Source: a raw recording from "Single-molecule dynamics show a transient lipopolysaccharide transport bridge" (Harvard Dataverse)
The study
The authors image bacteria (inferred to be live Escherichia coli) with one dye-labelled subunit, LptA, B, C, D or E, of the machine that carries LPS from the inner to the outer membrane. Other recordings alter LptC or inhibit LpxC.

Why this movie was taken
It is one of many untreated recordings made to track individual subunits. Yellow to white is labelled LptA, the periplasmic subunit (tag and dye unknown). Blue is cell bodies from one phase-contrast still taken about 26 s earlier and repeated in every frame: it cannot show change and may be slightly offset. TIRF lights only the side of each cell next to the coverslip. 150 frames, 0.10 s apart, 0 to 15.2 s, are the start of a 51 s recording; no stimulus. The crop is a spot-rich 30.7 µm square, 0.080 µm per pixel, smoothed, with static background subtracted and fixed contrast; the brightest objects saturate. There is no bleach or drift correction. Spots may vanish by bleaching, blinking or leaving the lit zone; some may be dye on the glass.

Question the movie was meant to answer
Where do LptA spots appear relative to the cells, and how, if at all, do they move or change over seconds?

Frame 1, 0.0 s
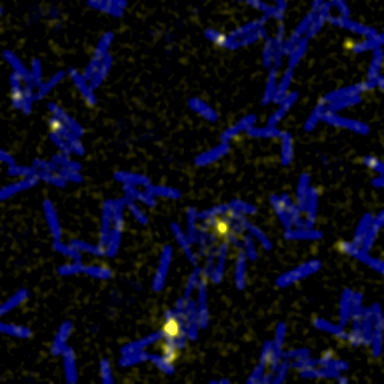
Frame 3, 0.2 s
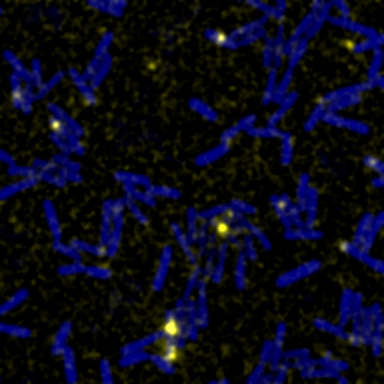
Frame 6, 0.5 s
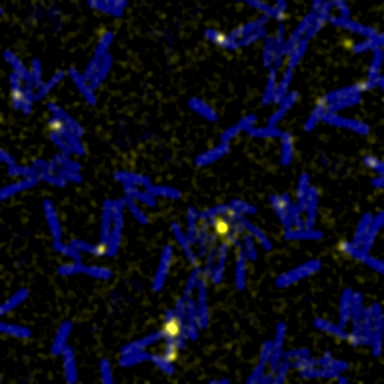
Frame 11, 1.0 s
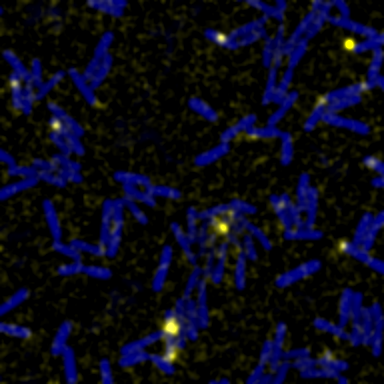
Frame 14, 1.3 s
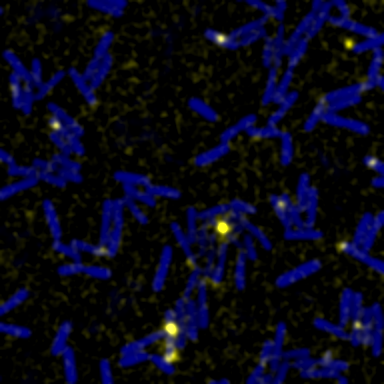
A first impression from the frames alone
Detected LptA is nearly as still as outer-membrane LptD and unlike mobile LptC. Seen here: most LptA spots stay within a spot's width, with a few excursions. From the summary's comparisons: about 40% of LptC tracks spread over 0.2 µm, against 9% for LptA and none for LptD, one recording each. Inference: most visible LptA may be anchored at the outer-membrane side, while many LptC-containing inner-membrane complexes are not bridged; the mobile LptA minority could be LptC-bound or partly assembled. Fast free LptA is invisible at this exposure, so fractions are biased.

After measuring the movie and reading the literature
Visible LptA stays put; LptC wanders more
In three recordings, 93 of 103 tracked spots of the LPS-bridge protein LptA stayed within a fifth of a micrometre, nearly as still as its outer-membrane partner LptD, while its inner-membrane partner LptC moved clearly more in one recording and modestly more in another.

What was not tested comes first: no two-colour, LptC-mutant or LpxC-inhibition recording was available, so which partner holds LptA is unknown.

The Lpt machine spans the envelope: LptC is anchored in the inner membrane, LptD is an outer-membrane barrel, and LptA is the soluble link. If visible LptA is held at the outer side, it should move like LptD rather than LptC.

I tracked spots over cells in three LptA, two LptC and one LptD movies. In LptA, 93 of 103 tracks stayed within 0.2 um; in LptD, 10 of 10; in LptC, 32 of 47 and 12 of 13. Median spread was 0.057-0.060 um for LptA, 0.051 for LptD, 0.158 and 0.096 for LptC. Median displacement of LptA barely grows with time, while that of LptC does.

So LptA stillness repeats in 3 of 3 movies, and the LptC median is higher in 6 of 6 movie pairs. But only 4 or 5 of 6 pairs reach p<0.05, depending on track length; the weaker LptC movie fails against some. Matching brightness and track length keeps the difference for both LptC movies. The 40%-versus-9% contrast does not generalise: one LptC movie gives 8%, and one LptA movie overlaps it, especially in its second half. Those fractions also change several-fold with linking radius. LptA is slightly more mobile than LptD in 26 of 27 comparisons, mostly without significance at ten frames.

The method selects slow molecules. Simulated noisy spots at D=3 um2/s gave no usable track, and at D=1 gave 0 or 5 from 25 molecules. The LptA one can see is held; the fraction of all LptA that is held is unmeasured. LptA tracks are enriched on cells, but glass dye could still supply up to about 30% in one movie, assuming uniform glass density. The mobile LptA minority survives removal of crowded tracks, so wrong linking is not established, nor is an LptC-bound pool.

Processing could have shaped the numbers. These are spot-rich crops of the first 15 s, smoothed, with separate contrast and static background subtraction; TIRF flattens curved cells, understating motion across the cell. These are unlikely to reverse the median order, but they could change fractions, and I could not check raw full fields.

The record shows that Figure 1 has tracking data for each subunit, so this comparison is almost certainly the source's own, though its text was not openable. The nearest paper I opened reports tighter confinement of FepA than TonB. Nothing secure is left as new.

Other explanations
1. Detection selection inflates the LptA-LptC contrast (about 0.75 that it contributes; compatible with the best explanation). Seen: simulated molecules at D=3 um2/s give 0 tracks of 10 or more frames at both brightnesses, and at D=1 give 0 (dim) or 5 (bright) from 25 molecules, versus 25-40 at D=0. Against: bright noise-free spots at D=1 are 96-100% detected and noisy ones 76%, so loss is mainly of long tracks. Free LptA being that fast is inference.
2. Dye on glass or debris explains LptA stillness (about 0.1). Against: enrichment on cells. For: if glass density is uniform, about 20%, 2% and 30% of on-cell spots in main, other2 and other4 could be glass dye; distant-glass tracks are as still (Rg 0.046-0.094). LptD is 8-fold enriched on cells, yet rests on 10 tracks, and the first mask put only 5 of 22 on cells.
3. Wobble or drift makes LptC mobile (about 0.1). Net common-mode shift over the movie is 0.3-0.4 um, too little over 10 frames; individual cell wobble is not excluded.
4. The mobile LptA minority is wrong linking. Weakened: among tracks with no other detection within 13 px it persists (>0.15 um: main 2 of 21, other2 8 of 25, other4 3 of 37). Spots blinking in sequence within 0.4 um remain possible (0.35). For: it shrinks with a 3 px link, which also truncates real motion. A real LptC-bound pool: 0.3; other real motion: the rest.

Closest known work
Nearest paper opened: PMC5147803, FepA confined to 0.18 um radius in the outer membrane and TonB to 0.27 um in the inner membrane. Same: single-molecule tracking in live E. coli, outer partner in the smaller region. Differs: no Lpt proteins, no soluble bridge subunit.
PMC8727689 (opened): LptA needs both docking sites and LPS; same logic, biochemical, no mobility.
PMC12498426 (opened): cites Tork et al. 2023 for LPS stabilising the bridge; its passages read contain no tracking.
PMC13742822, PMC12738788, PMC12557396 (opened): structures or LptDE binders; no mobility found.
PMC10842706 (source; tried, not openable): same movies.
Left as new: nothing secure; the Lpt ordering is almost certainly the source paper's own (inference).

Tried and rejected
First mask left cell clusters hollow and misclassified spots; replaced by filled clusters. Threshold 25 admitted noise in other5 (137 detections per frame). Image-correlation width barely changed even in mobile LptC, so it is no evidence of stillness; its amplitude at lag 20 (LptA 66-80%, LptC 17% and 52%, LptD 85%) mixes motion and blinking. The first simulation lacked noise and was too optimistic; repeated with an assumed 150 photons per spot, which is not calibrated to the camera. My earlier draft gave linking errors about 0.5 for the LptA minority and said LptA was not consistently above LptD; the isolated-track test and a recount of a check contradict both. A sixth folder (other6), not opened by me, was present; a check counted and read it incidentally, but it was not analysed, to respect the five-movie limit. The record was read in the same batch as the first track statistics, so later analysis was not blind to the title.

